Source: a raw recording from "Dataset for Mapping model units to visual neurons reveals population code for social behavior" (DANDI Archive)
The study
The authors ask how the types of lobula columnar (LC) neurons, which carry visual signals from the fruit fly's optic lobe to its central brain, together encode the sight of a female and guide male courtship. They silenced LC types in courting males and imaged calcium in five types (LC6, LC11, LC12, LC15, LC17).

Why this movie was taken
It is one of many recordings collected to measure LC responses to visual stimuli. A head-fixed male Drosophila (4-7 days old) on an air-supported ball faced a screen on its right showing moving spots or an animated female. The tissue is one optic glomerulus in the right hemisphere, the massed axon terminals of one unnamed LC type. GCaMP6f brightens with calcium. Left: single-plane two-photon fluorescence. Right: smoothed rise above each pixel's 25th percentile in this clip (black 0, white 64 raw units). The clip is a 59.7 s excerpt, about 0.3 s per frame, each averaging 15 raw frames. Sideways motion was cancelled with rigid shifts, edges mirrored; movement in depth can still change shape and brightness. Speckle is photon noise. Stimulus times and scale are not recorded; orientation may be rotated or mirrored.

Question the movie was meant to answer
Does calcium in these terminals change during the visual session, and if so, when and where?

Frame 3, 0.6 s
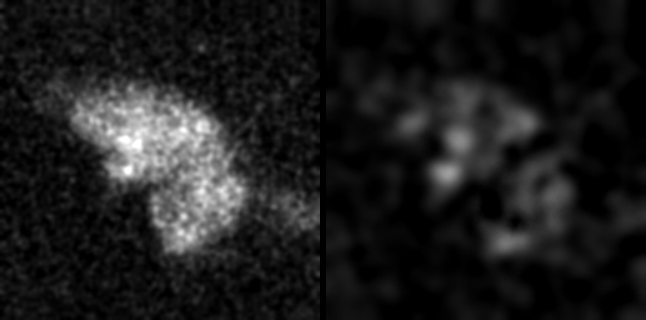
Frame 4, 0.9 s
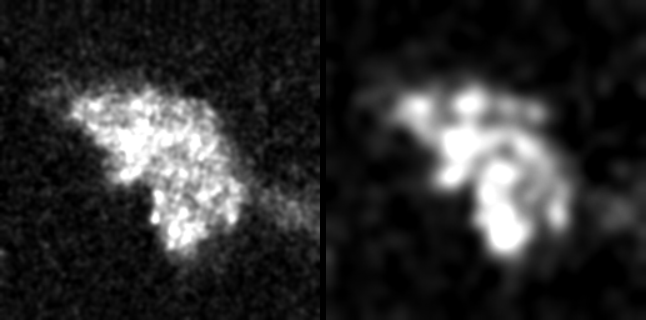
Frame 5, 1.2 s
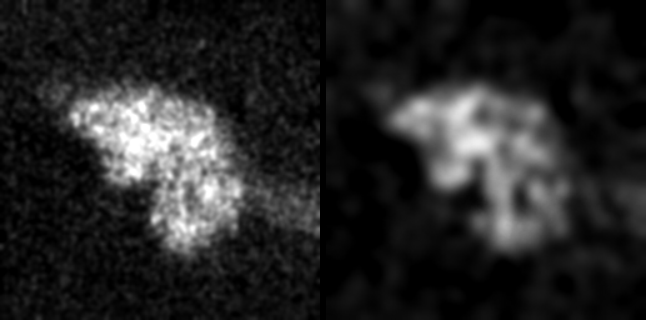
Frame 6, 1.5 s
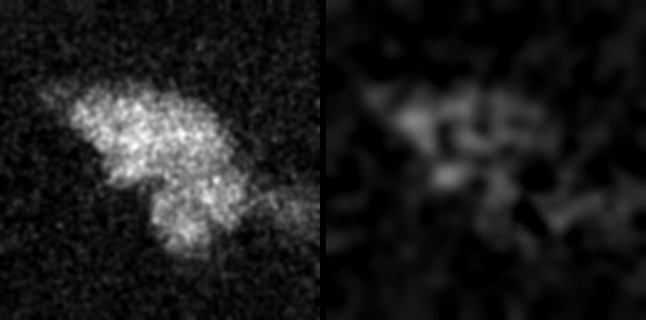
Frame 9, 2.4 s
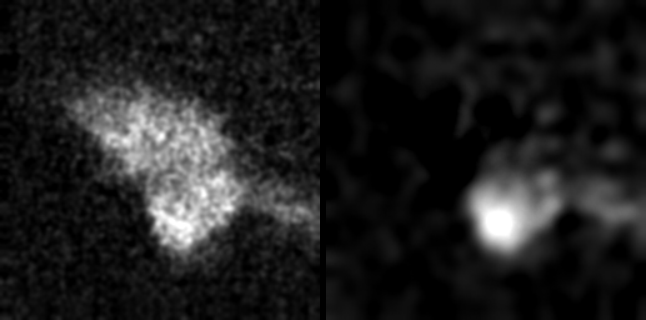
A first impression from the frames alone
One brief, broad rise stands out as the likeliest shared calcium transient. Seen: between 0.6 and 0.9 s the rise goes from weak patches to strong signal through the interior and reaches the display ceiling. It stays broad at 1.2 s, is patchy at 1.5 s and is near baseline by 1.8 s. The upper arm interior brightens by over a third (from the notes) while its outline barely changes. Known: an onset within 0.3 s and a decay under a second suit GCaMP6f in terminals after brief drive. Inference: many LC axons of this type were depolarised together. Movement clearly contributes in the lower lobe, whose outline narrowed at the peak.

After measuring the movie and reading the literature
One brief, glomerulus-wide brightening, probably real calcium
Once in this minute-long clip, a whole cluster of a male fly's visual nerve endings brightened by about 40% for roughly half a second, which is more likely ordinary nerve activity than brain movement, although what triggered it is unknown.

What is missing comes first: no red marker, depth stack, stimulus log or ball log is available, so calcium is inferred and its trigger is untested.

What is seen: once in 200 frames the whole glomerulus brightened. Between 0.6 and 0.9 s its mean jumped to 40% above median, stayed 25% up at 1.2 s and was near baseline by 1.8 s; nothing else exceeds about 14%. In the upper-arm interior, away from edges, successive frames were 37, 28, 8 and 3% up. At the peak 99% of pixels were more than 10% up. Clipping makes the peak a lower bound.

Movement is the serious rival. The excerpt opens in its largest displacement, with the lower lobe dim and narrow, and leaves no earlier baseline. Frame 4's shape is also among the worst matched in the clip (99.5th percentile), so models built on other frames partly extrapolate. Even so, movement alone fits poorly. From frame 4 to 7 the in-plane position holds while the brightness decays, and 24 later or earlier-unrelated frames at that position average only 2% up, at most 13%. A shape model with each frame's neighbourhood left out still leaves frame 4 at +35% and frame 5 at +23%, the only 2 of 200 above 20%. None of the four later displacement episodes reaches 20%. The known motion pattern, frame 9, brightens one lobe and dims the other. Far background is flat, so detector gain did not change. Contrary to the first reader, the lower lobe was of normal width at the peak. I put calcium at about 88%.

Broad rises of at least 25% occur in 2 of 5 other movies, with half-decays of 0.52 and 0.54 s against 0.38 s here. They show that such events happen in this dataset, not that this one repeats. The background drops 7 times across movies, which I infer is the screen going dark; 6 of 7 are followed by a rise of 7% or more, without a shuffled control, and none coincides with frame 4. A moving spot or the animated female is therefore a likely trigger, but this is a guess from the session design.

Nothing here is new in kind. The source paper plots summed, repeat-averaged glomerulus responses; Wu et al. measured responses throughout a glomerulus without clear retinotopy; Turner et al. found large trial-to-trial gain changes, with a red motion control. The result is an ordinary single-trial example, best settled by the stimulus log and raw frames.

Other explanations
Depth movement alone (about 10%). For: displacement and a dim lower lobe in frames 1-3, unusual shape at frame 4. Against: 4 of 5 upward displacement episodes show no comparable rise (upper-arm maxima +7, +11, +19 and -1%; the +19% one coincides with a background drop), and this is the fifth; brightness decays at constant in-plane position; the rise covers nearly all pixels. A plane never revisited cannot be excluded.
Detector gain or laser power (about 2%). Gain: against, flat far background. Laser power: not well excluded, since that background is mostly an additive light level.
Calcium tied to movement or internal state, or spontaneous (about 25% of the calcium reading). For: timing at the end of the displacement. Against: 0 of 4 later episodes reach 20%; Turner et al. report that walking suppresses small-object glomeruli and leaves looming responses unchanged.
Dark screen-filling loom (about 10% of the calcium reading, within the visual share). The background drops 7 times in the movies, inferred to be screen light lost. Core maxima within 6 frames of onset: +7 and +15% (main), +53 and +16% (other3), +20 and +15% (other4), -1% (other5). So 6 of 7 have a rise of 7% or more, some of it within ordinary fluctuation and with no shuffled control; the other5 value is affected by clipping at the display floor. No drop accompanies frame 4.

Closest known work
Nearest: PMC5293491, Wu et al. 2016 (opened, passages): LC responses to localised stimuli could be measured throughout a glomerulus cross-section without clear retinotopy. Same: broad calcium response over a glomerulus. Differs: GCaMP6m, females, LC6/LC11/LC16, known stimuli. Nothing of biological substance is left as new; what remains is one undescribed single-trial example.
PMC11136655 (opened, passages): the same dataset; summed responses of LC6, 11, 12, 15 and 17. Differs: averaged over repeats, no spatial map in the text read.
PMC9651947, Turner et al. 2022 (opened, passages): large shared trial-to-trial gain changes, some presentations failing, with tdTomato as motion control. Could explain a response that does not recur; differs in imaging many glomeruli with syt1GCaMP6f.
PMC7744102, LC6 looming readout (opened, passages): LC6 glomerulus lacks obvious retinotopy, LC6 responds to looming; focus is on downstream cells.

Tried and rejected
Display artefact: the right panel saturates only at frame 4, but the rise stands in the left panel too.
Sideways redistribution of light: rejected, total light rises 41%.
Lower-lobe narrowing at the peak: not found.
Brightness following in-plane shift: r 0.15 with the upper arm excluding the event; but r -0.49 with total light, so movement does change brightness in this clip.
Fixed subset of axons: frames 4 and 5 agree (r 0.56), frames 108-110 do not.
Shape model repeated with each frame's neighbourhood left out: residual fell from 10.6-12.9 to about 9 SD and the frame-4 shape proved unusual; probability lowered from 93 to 88%.
First script failed for a missing module.
Processing: averaging 15 raw frames (0.3 s) hides the true onset and could blend rapid movement within frame 4, but the rise persists in frame 5 at fixed position. Rigid shifts and mirrored edges conserve interior tissue and could not create a 40% rise; frame edges were not used for it. The single plane could turn depth movement into brightness. Excerpting removes any pre-event baseline and puts the event at the first second. The 25th-percentile baseline and 8-bit clipping affect size, not existence.

